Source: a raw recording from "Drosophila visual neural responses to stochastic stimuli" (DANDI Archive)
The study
The authors image neurons of the motion-detection circuit in the optic lobe of living fruit flies viewing visual stimuli. They alter ion channel expression in single cell types to ask how the timing of excitatory and inhibitory inputs sets the speed tuning of motion detection.

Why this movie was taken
It is one of many recordings, of control flies and flies with different knockdowns in Mi1, made to measure visual responses; it was not chosen for what it shows. This female carries RNAi against a nicotinic acetylcholine receptor in Mi1, an excitatory medulla input to the T4 motion detectors. Mi1 expresses GCaMP6f, brighter when calcium rises. There is one two-photon fluorescence panel (930 nm excitation). The clip is an excerpt (raw frames 9051-9830 of 11577) lasting 59.69 s, with 195 frames of about 0.31 s, each averaging 4 raw frames, so faster changes are blurred. Times assume 13 Hz; a header saying 3 Hz is taken to be an error. The stimulus and its times are not stored, and 0 s is only the clip start. Stored frames appear already motion-corrected, which can leave black margins and jumps. Horizontal stripes or uniform flicker are probably stray stimulus light. Contrast is fixed within this movie but set separately for each; smoothing is 1 px. Scale is unknown; the picture may be rotated or mirrored.

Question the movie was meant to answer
Does Mi1 calcium fluorescence change during the clip, and if so where, when and how fast?

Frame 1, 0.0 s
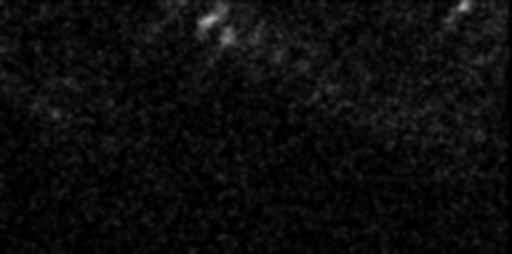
Mi1 is a columnar neuron of the fly medulla, repeated about once per point of visual space, so neighbouring cells carry neighbouring pieces of the image. In earlier work Mi1 responds to light increments, because its main input L1 releases less glutamate in light and relieves an inhibition carried by the chloride channel GluClα. That synapse is not the only route: removing GluClα from Mi1 alone leaves its light responses intact, and L5 and GABAergic C2 also contact it [PMC6845231]. C2 feedback sharpens Mi1's timing and lowers its gain [PMC13211874]. Cholinergic Mi1 gives T4 a fast excitatory input [PMC8891015], whose timing against inhibition helps set speed tuning. Knocking down a nicotinic receptor subunit in Mi1 should weaken whatever cholinergic drive it receives, and the recording asks whether its visual calcium responses change in size or timing.

At this moment GCaMP6f is mostly dim. Two adjacent compact patches and a third far to one side, an obliquely running neurite cut off by the edge of the view, stand out. A faint, broken row of spots runs from the bright pair, probably Mi1 arbors from successive columns within one medulla layer. The rest is close to noise. A bright patch could be a process with higher calcium, or simply one with more indicator or better focus; a single frame cannot separate these. Only later brightening and decay at a fixed place would reveal calcium activity.

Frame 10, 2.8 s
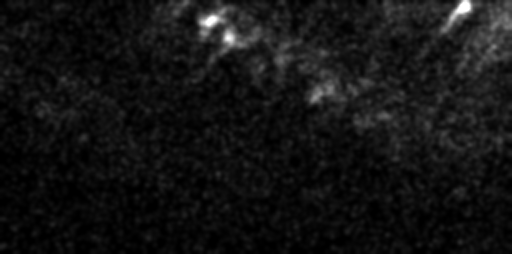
Mi1 calcium probably rises across many columns at once here, after a brief low. GCaMP6f dims in the pair and the far neurite by 0.6 to 0.9 s and is still weak at 1.2 s. At 1.5 s the pair, the two faint patches beside it, an arbor midway along the row and the far neurite all brighten in the same 0.3 s step; the far neurite and mid-row arbor roughly double. The adjacent pair then goes on climbing to about 2.5 s, and the mid-row arbor brightens further at 2.8 s, when the haze beside the far neurite has also grown. Each step takes a few hundred milliseconds, plausible for GCaMP6f following graded depolarisation.

A shared onset would fit a stimulus change seen by many columns together, such as a wider luminance increment, with smaller differences added by what each column views. The tissue away from the row gains almost nothing, so added stray light is a poor explanation. A small shift in focal depth remains possible, because the picture is being shifted by motion correction until about 1.2 s and thin processes become clearer as the patches brighten. If this is calcium, the knockdown has not silenced these Mi1 cells, but without a control its effect on size or timing cannot be judged.

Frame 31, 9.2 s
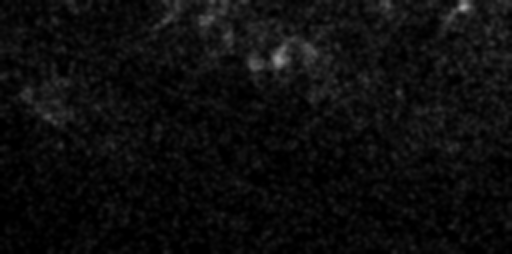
Mi1 columns now change calcium out of step, as expected if each follows its own part of a changing image. The adjacent pair holds its GCaMP6f signal to about 4.6 s, then fades and is weak by 6.2 s. At that moment the far neurite is at its brightest, and the haze beside it resolves into parallel fibres, probably neurites of neighbouring columns. After a brief dip of the whole row at 6.5 s, these dim steeply by 7.1 s. One of the two patches between the pair and the mid-row arbor is already bright at 6.8 s and both are by 8.3 to 9.2 s, while the mid-row arbor and far neurite fade. From 8.0 s a diffuse patch well to the other side of the pair also appears. It lies off the row, in a fainter parallel band joined to it by thin oblique processes, so it is probably an arbor in a second medulla layer rather than another column of the same row.

Opposite changes at the same time argue against uniform stray light or a simple loss of focus, though tilt or depth drift could still add to the newly clear, hooked outline. The falls probably reflect returning inhibition and calcium clearance, slowed by the indicator. The unknown stimulus prevents assigning any response to light or dark.

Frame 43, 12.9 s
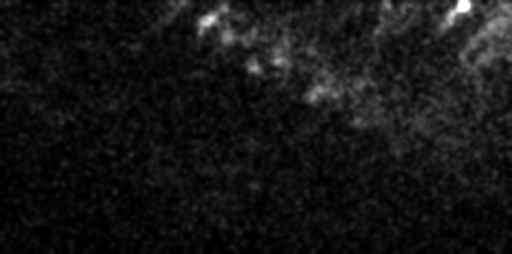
Mi1 columns fall together and then recover in two shared steps, with GCaMP6f returning at the same arbors as before; this strengthens the case for calcium signalling. The adjacent pair brightens again by 10.5 s, while the diffuse patch in the second layer fades. By 11.7 s most of the row is weak and the two patches next to the pair are nearly lost. The far neurite and mid-row arbor rise together at 12.0 to 12.3 s and the parallel fibres reappear; all sag at 12.6 s. At 12.9 s the whole row brightens nearly twofold within 0.3 s, and only then do the two patches recover.

The far neurite and mid-row arbor keep step, as they did at 1.5 s, which would be expected if the neurite and fibres belong to the columns whose arbors fill that part of the row. The two patches missing the first step suggests that their columns see something different. The broad rise may reflect many columns receiving similar input, such as a wider luminance change. A shift in depth could contribute to any one step, although the arbors keep their places.

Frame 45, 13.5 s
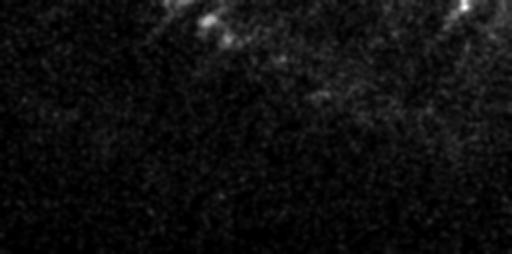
Most Mi1 columns lose calcium again within about 0.6 s, so the broad activation was brief. GCaMP6f is already weaker in the mid-row arbor and the two patches beside the pair at 13.2 s, while the far neurite still mostly holds. By 13.5 s that neurite has dimmed too, its parallel fibres have almost vanished, and one of the two patches is nearly lost. The adjacent pair declines less and stays bright.

The fall probably combines renewed inhibition, which closes voltage-gated calcium channels, with calcium clearance; its speed is plausible for GCaMP6f. The pair holding while its neighbours fade would fit columns viewing different parts of the image. A small spot just beyond the pair, with a thin process trailing from it, brightens at 13.5 s, but it sits at the edge of the view, where a slight tissue shift would expose it. It is not the second-layer patch of 9.2 s, which stays dim, so it is no sign of a repeating seesaw between the two ends.

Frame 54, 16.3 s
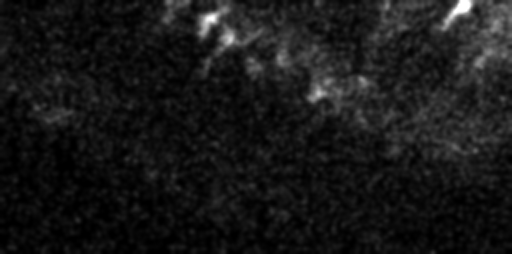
Mi1 columns recover, collapse and recover again, largely together. GCaMP6f rebuilds at 13.8 s in the pair, the mid-row arbor and the far neurite in one step, and stays up to 14.8 s. By 15.4 s the pair, the mid-row arbor and the far neurite are all weak. The pair is back at 15.7 s while the mid-row arbor and far neurite are still low; these follow at 16.0 s, and the two patches beside the pair at 16.3 s, when much of the row is active. The diffuse patch in the second layer also brightens about 1.6-fold at 16.3 s, its first clear signal since about 9 s.

A shared fall and return would fit a luminance change spanning many columns, with inhibition returning and then lifting. The low lasts two frames in the mid-row columns, too long for a single jolt of the tissue, but at its start the far neurite shows a longer, thinner process than before or after, so a brief depth shift probably contributes. The order of return runs from the pair to mid-row and then to the patches, so it is not a simple sweep along the row. The patches again come last, perhaps because their columns respond later or their weaker signal emerges from noise later.

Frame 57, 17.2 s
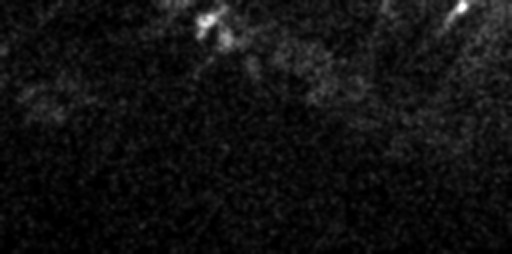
Calcium probably falls in the Mi1 columns from mid-row toward the far neurite, while the adjacent pair ends about as active as it began. GCaMP6f in the mid-row arbor drops by 16.6 s, recovers little at 16.9 s and is a faint haze by 17.2 s. The two patches beside the pair hold until 16.9 s, then fade. The far neurite weakens last, and the haze beside it thins. The diffuse patch in the second layer stays bright throughout, so its cells hold their calcium while the mid-row columns lose theirs. Returning inhibition reaching columns at different times could produce this, with calcium clearing over several hundred milliseconds.

The pair's own dip is less convincing: it dims to about half at 16.6 s and is back at 16.9 s, and its thin process weakens and returns with it. A brief depth shift could explain that as well as a calcium fall and rebound, although the far neurite and the two patches barely dim at the same moment.

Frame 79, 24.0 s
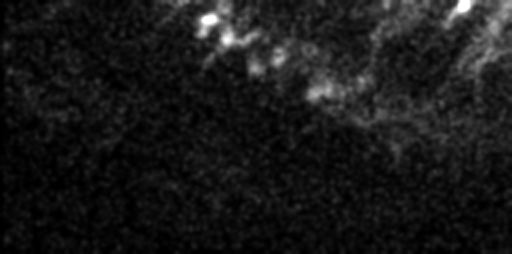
Mi1 columns pass through a longer low in calcium, then rise together to the strongest row-wide activity so far. GCaMP6f in the far neurite is nearly lost by 18.8 s and stays so to 20.9 s. Within that low, from 19.1 to 20.0 s, the two patches beside the pair brighten for about a second, so these columns do not fall with the rest; they did the same near 9 s. The pair weakens but never disappears. After a one-frame flicker at 21.2 s the far neurite and mid-row arbor recover from 22.2 s, the pair climbs steadily from about 21.5 s, and at 23.4 s all of these and the two patches step up together, peaking at 24.0 s.

A ramp in most of the row that the patches join only at its final step fits columns seeing different parts of a stimulus that also contains a shared change. The earlier broad rises began near 1.5 and 12.0 s, so this one, again about ten seconds later, suggests a repeating stimulus. The final rise, over less than a second, probably reflects calcium entry across many columns. Yet fine processes sharpen everywhere, the background lifts slightly and a motion-correction margin appears, so better focus and perhaps some stray light may exaggerate its size.

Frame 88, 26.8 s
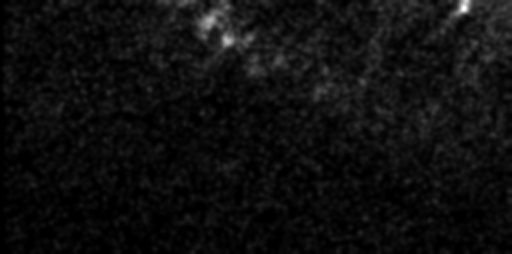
Mi1 columns hold their shared calcium signal, with one dip, for two more seconds and then lose it across the row within about 0.6 s. GCaMP6f drops in the pair, the two patches and the mid-row arbor by 24.3 to 24.6 s, then returns. At 25.2 s the far neurite and its parallel fibres are strong while the patches are weak again. From 25.5 to 26.2 s the pair, both patches, the mid-row arbor and the far neurite are all bright together, with the mid-row arbor and far neurite near or above their level at 24.0 s. The mid-row arbor and far neurite then fall steeply at 26.5 s, when the two patches still hold most of their signal; 0.3 s later the patches have faded, the far neurite has shrunk and only the pair remains clear.

A sustained plateau followed by a rapid fall resembles Mi1's recorded response to a light step, which settles to a plateau and drops when the light goes off [PMC13211874], though the stimulus here is unknown. Returning inhibition over many columns, followed by calcium clearance, could explain the fall. The motion-correction margin is present both during the plateau and after it, so a sideways shift does not mark this change; a depth shift could still contribute.

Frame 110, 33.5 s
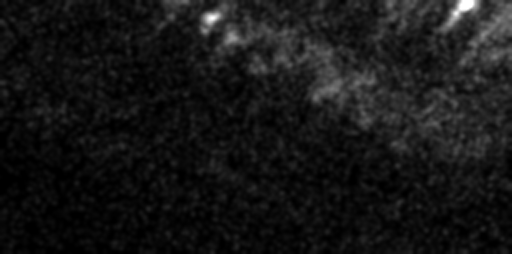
Mi1 columns from mid-row to the far neurite stay low in calcium for about five seconds, then rise strongly. Between 28.0 and 31.4 s GCaMP6f stays weak in the far neurite, but the pair and the two patches beside it remain active: the patches are up from 28.9 to 29.8 s, and at 30.8 s the pair roughly doubles and the patches nearly triple for two frames. The far neurite starts to recover at 32.3 s, when the patches have nearly vanished, and the mid-row arbor follows 0.3 s later. By 33.5 s the far neurite is very bright, its parallel fibres are strong, and a continuous band of probable arbors extends beyond the mid-row arbor. The patches remain only hazy.

The broad rise starts about ten seconds after those near 1.5, 12.0 and 22.2 s. Control and knockdown flies of the same study also brighten on a cycle of about ten seconds, so a repeating stimulus is the likely driver. The patches light up in the opposite part of the cycle, as they did near 9 and 19.5 s, which fits columns viewing a different part of that stimulus. The dark region away from the row barely lifts, so stray light cannot explain the rise. The band is more diffuse than before, so a change of depth could still alter its shape.

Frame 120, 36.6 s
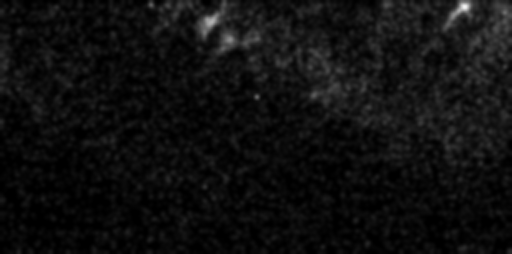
Mi1 columns reach another row-wide calcium peak, hold a fluctuating plateau for nearly two seconds and then lose it quickly. GCaMP6f changes little in the far neurite and mid-row arbor to 34.2 s while the pair keeps rising. At 34.5 s the pair, both patches, the mid-row arbor and the far neurite all brighten in one step. The whole row then drops by about a third at 34.8 s, recovers at 35.1 s, sags at 35.4 to 35.7 s and rebounds at 36.0 s, mostly in the mid-row arbor and parallel fibres. By 36.6 s the patches and mid-row arbor are nearly lost and the far neurite is thin.

The plateau and final decline would fit sustained drive followed by returning inhibition and calcium clearance, as around 26 s. The swings within the plateau could be responses to a flickering or moving pattern, blurred by averaging. Brief depth shifts could also cause some, because thin processes appear beside the pair and far neurite at 34.2 s as the arbors narrow. The patches take part in the 34.5 and 35.1 s peaks but contribute less at 36.0 s, so they follow this drive only in part.

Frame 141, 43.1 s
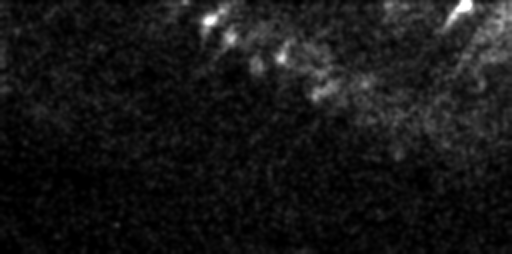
Mi1 columns first split into opposing groups, then rise to another row-wide calcium peak. After a brief partial return at 37.5 s, GCaMP6f in the far neurite and mid-row arbor is nearly lost by 38.8 s. The two patches beside the pair meanwhile emerge at 38.5 s and, after a dip near 39.1 s, are strong at 39.7 to 40.0 s, when the far neurite is only a thin streak. By 40.9 s both ends are dim. The pair and far neurite gain modestly by 41.8 s; at 42.5 s the pair, patches, mid-row arbor and parallel fibres all step up together, and by 43.1 s the row is at its peak, with the far neurite brightest.

The broad rise again comes about ten seconds after the last, and the patches again fill the gap, as they did near 9, 19.5 and 29 to 31 s. That regular alternation, confined to two compact arbors with only fainter companions near them and along the direction the neurites run, fits a group of columns viewing its own part of a repeating stimulus better than a random tilt of the tissue. Release of many columns from inhibition, followed by calcium entry, is a plausible cause of the shared rise. The area beyond the row stays dark, arguing against stray light, but sharper fibres suggest that better focus may enlarge the peak.

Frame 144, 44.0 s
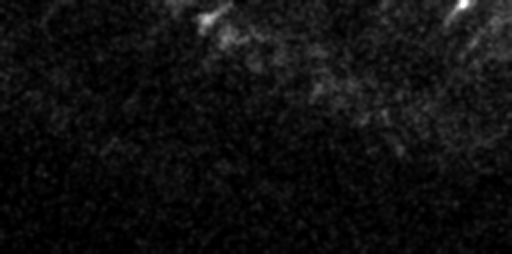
Mi1 columns lose the shared calcium peak almost as soon as they reach it, most of the fall coming in the first 0.3 s and a slower loss after that. By 43.4 s GCaMP6f has dropped together in the pair, the two patches, the mid-row arbor and the parallel fibres, and the far neurite has narrowed. The patches and mid-row arbor linger as weak spots at 43.7 s, when the far neurite partly rebounds, then are nearly lost by 44.0 s, while the far neurite and the outer member of the pair stay clear.

A common fall would fit inhibition returning to many columns at once, with calcium clearance setting the slower tail. The first drop, about 40 percent across the row, is within reach of the indicator, since GCaMP6f releases calcium at up to about 5 per second at room temperature [PMC5138832]. In a control fly of the same study, arbors also fall by about a quarter within one frame while a cell body in view barely changes, so such drops need not be movement. Here, though, a side process beside the pair's inner member appears, fades and returns between frames, so a small depth shift may add to the loss, and with averaging this remains a poor measure of Mi1's decay time.

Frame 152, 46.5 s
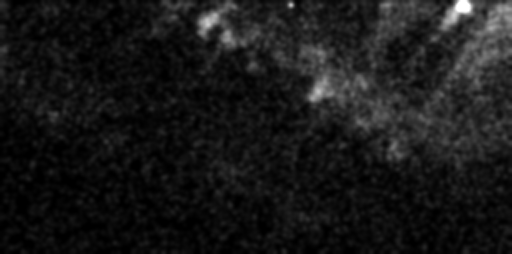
Mi1 columns from mid-row to the far neurite regain calcium gradually over about two seconds, while the pair changes less. GCaMP6f is lowest across most of the row at 44.3 s, but the far neurite is bright again by 44.9 s and stays so. The mid-row arbor builds from 44.6 s to its brightest at 46.5 s, more than doubling, when the parallel fibres are also strongest and trace a path toward the row, as neurites supplying those arbors probably would.

This slow climb fits a gradual lifting of inhibition better than a single abrupt focus jump, and the dark area beyond the row argues against stray light. Slow tilt remains possible, because the pair stays within about a third of its level as the opposite end brightens and the fibres sharpen. The two patches beside the pair emerge only modestly at 45.2 to 45.5 s and then fade before the mid-row peak, so they still follow a course of their own.

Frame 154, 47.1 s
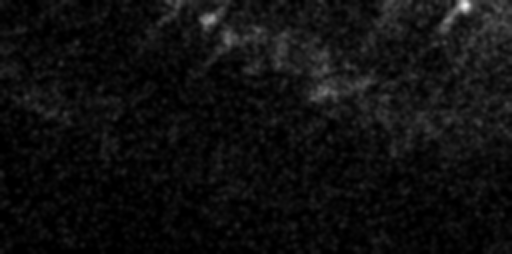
Mi1 columns from mid-row to the far neurite lose in about 0.6 s much of the calcium signal they had built over two seconds, ending an active spell of about five seconds that began at 42.5 s. GCaMP6f in the parallel fibres drops first and most steeply, already weak at 46.8 s and almost lost by 47.1 s. The mid-row arbor declines in two steps to a faint patch, and the far neurite stays bright at 46.8 s before dimming. The pair also weakens, so this is not the alternation between groups seen earlier.

The broad activity also ended near 26.5 and 36.6 s, so this fall keeps the cycle of about ten seconds and probably marks a change in the stimulus. Inhibition returning across many columns, with calcium then clearing, could produce it, and its speed is within what GCaMP6f allows. Thin processes emerge beside both members of the pair while the far neurite narrows into a streak, so a depth shift may add to the loss. Frame averaging also hides the true course, so the rapid fall should not be read as Mi1's own decay time.

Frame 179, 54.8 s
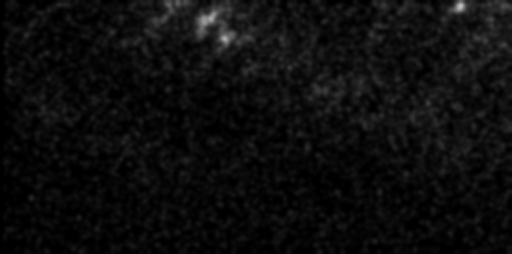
Mi1 columns sink to a row-wide calcium low of about four seconds and then recover, strongly at first in mid-row and later in the adjacent pair. GCaMP6f in the far neurite thins to a weak streak by 48.3 s, and by 49.5 s the mid-row arbor and the two patches are nearly lost and the pair is dim. The patches return faintly at 50.5 to 50.8 s. At 52.0 to 52.6 s the far neurite, mid-row arbor and parallel fibres rise sharply, the mid-row arbor reaching about its level at 43.1 s, while the pair is still modest. The mid-row arbor and far neurite dip at 53.5 s and return at 53.8 s, when the pair strengthens abruptly; by 54.8 s the mid-row arbor is faint and the pair is the most active site.

The rise starts about ten seconds after that at 42.5 s, continuing the cycle, so a repeating stimulus probably drives it. The pair coming up more than a second after mid-row would fit columns seeing the change at different times. The far neurite shrinks from streak to spot as a motion-correction margin appears at 54.8 s, so tissue movement probably contributes to that last drop.

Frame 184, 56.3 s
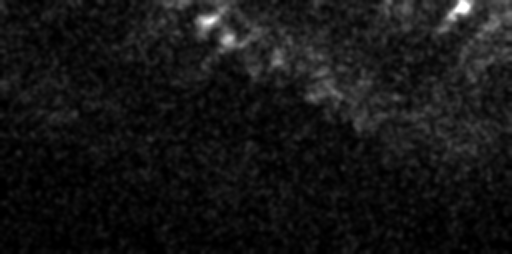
Mi1 columns probably regain calcium together after a dip of about a second within an active spell. Across both patches, the mid-row arbor and the far neurite, GCaMP6f is weak at 55.7 s, and the pair has also dropped. By 56.0 s the pair's inner member, the patches and the mid-row arbor have all risen, and by 56.3 s probable arbors form a diffuse band toward the far neurite, which is brightest, with its parallel fibres returning. A rise over 0.6 s fits many columns being released from inhibition and calcium entering. The tissue beyond the row stays dark, and the process beside the pair's inner member keeps its place through dip and rise, so stray light or a large focus jump is less likely; the sharper row edge still leaves room for a small one.

The far neurite's earlier jump at 55.1 s is weaker evidence: it regains its streak shape as the correction margin disappears, which supports movement at 54.8 s. The patches rise with the mid-row arbor this time, as expected for a change that reaches all these columns at once.

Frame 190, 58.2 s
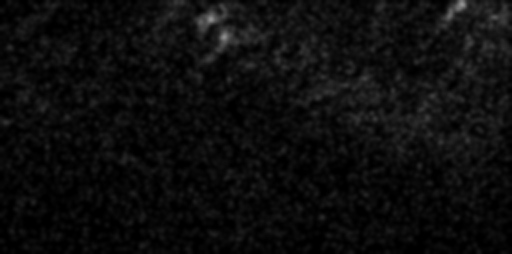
Mi1 columns lose the shared calcium signal in a staggered decline lasting over a second. GCaMP6f in the far neurite and the haze beside it falls from 56.6 s on, and is well down at 56.9 s, when the pair, both patches and mid-row arbor are bright, after a brief dip in the pair. The mid-row arbor then fades by 57.2 s and is almost lost by 57.5 s; the patches remain faintly visible until 57.8 s and are gone by 58.2 s. Only the weakened pair and a thin, dim far neurite still stand out.

The broad activity ends about ten seconds after the fall at 46.8 to 47.1 s, in keeping with the cycle, so a stimulus change probably ends it. The slower course fits inhibition returning column by column and calcium clearing; the far neurite falling first would fit its column seeing the change earlier. Tilt could still contribute to that order, and the process beside the pair's inner member weakens and returns, so small depth shifts may continue. Without stimulus times, the decline cannot be attributed to light or dark, or to the knockdown.

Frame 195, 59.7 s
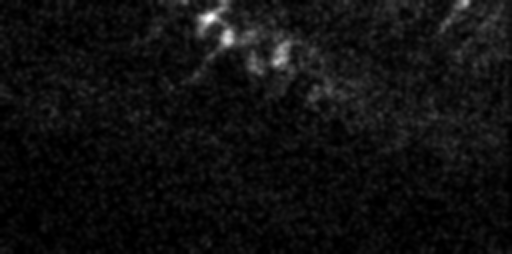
Mi1 columns at the pair's end regain calcium within about 0.6 s, while the mid-row columns stay quiet. GCaMP6f rises first in the pair, the outer member already at its peak level at 58.5 s; the inner member is brightest at 58.8 s, when the two patches are also strong. The far neurite brightens slightly for these two frames and fades again. All dim at 59.1 s, then partly recover by 59.7 s, when the patch farther from the pair is at its brightest of the whole clip. The mid-row arbor stays a faint haze, the far neurite ends as a thin streak and its parallel fibres do not return.

The patches thus become active once more while the mid-row columns are in their low, as near 9, 19.5, 29 to 31 and 40 s. This recurring alternation fits release from inhibition confined to one group of columns viewing a different part of a repeating stimulus, and makes chance tilt toward this end less likely, though not excluded. The dip and rebound are less secure: the process beside the inner member stays visible as the pair dims, then is long and sharp at 59.7 s, so a depth shift may contribute.

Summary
Mi1 carries light signals through each medulla column and excites T4. In earlier work its light response depends on relief from glutamatergic inhibition, but not on Mi1's own L1 synapse alone [PMC6845231]; GABAergic feedback sharpens it [PMC13211874], and cholinergic inputs, which the knockdown should weaken, may add to it. Here GCaMP6f signal repeatedly rises and falls at the same probable Mi1 arbors and neurites, on a cycle of about 10 s. From mid-row to the far neurite and its parallel fibres, activity is high for roughly five seconds, broadly 1.5 to 7, 12 to 17.5, 22 to 26.5, 32.5 to 36.5, 42.5 to 47 and 52 to 57 s, with lows between near 9.5, 19.5, 28.5, 40 and 49.5 s. Sharper row-wide rises and dips lasting 0.3 to 1 s ride on these spells. The two patches beside the pair follow a different course: they join many shared peaks but are also active during the lows, near 9, 19.5, 29 to 31, 38.5 to 40 and 59.7 s. Columns viewing different parts of a repeating stimulus would produce this. Many rises and falls are shared within one frame, so no fixed lead of the far neurite exists. A diffuse patch away from the row, bright near 8 to 9 and 16 to 18 s, probably lies in a second medulla layer.

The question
Yes, for change, place and approximate time. GCaMP6f fluorescence changes in the pair, its neighbouring patches, the mid-row arbor, the far neurite and its parallel fibres, up to about fourfold between lows and peaks. Calcium is the likely main cause of the 10 s cycle: two other knockdown flies and a control fly show a cycle of about 10 s, and in the control the arbors swing while a cell body in view stays almost steady. The dark tissue beyond the row argues against stray light. Broad rises take from one frame (0.3 s) to about 2 s; falls take 0.3 s to over a second. Individual fast dips may include small depth shifts, as thin processes appear or narrow with some of them, but similarly abrupt falls in the control arbors occur with little change in the cell body, so fast drops are not simply movement. True kinetics remain unknown given frame averaging, indicator speed and missing stimulus times. One control fly and separately set contrast do not allow the knockdown's effect to be judged.

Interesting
1. The broad activity recurs regularly, about every 10 s, for about half of each cycle. A repeating stimulus is the likely driver, because other flies show the same period; slow brain movement or behavioural state would not be expected to share it. Confidence in the rhythm is high, in a stimulus cause moderate to high. Aligning the recording with the stored stimulus sequence would settle it.

2. The two patches are active in the lows of the rest of the row, in most cycles. Their signal is confined to these arbors, with fainter companions along the direction the neurites run, which suggests one group of columns with its own receptive field. Confidence in a neural cause is moderate. Mapping each column's receptive field and imaging several depths would test it.

3. The pair stays visible through most lows, while mid-row arbors nearly vanish. Its columns may have higher resting calcium, or simply more indicator or better focus. The difference is fairly certain, its meaning is not. Comparing GCaMP6f with a co-expressed red marker in darkness, with and without the knockdown, would show whether resting calcium differs and whether nicotinic input sets it.

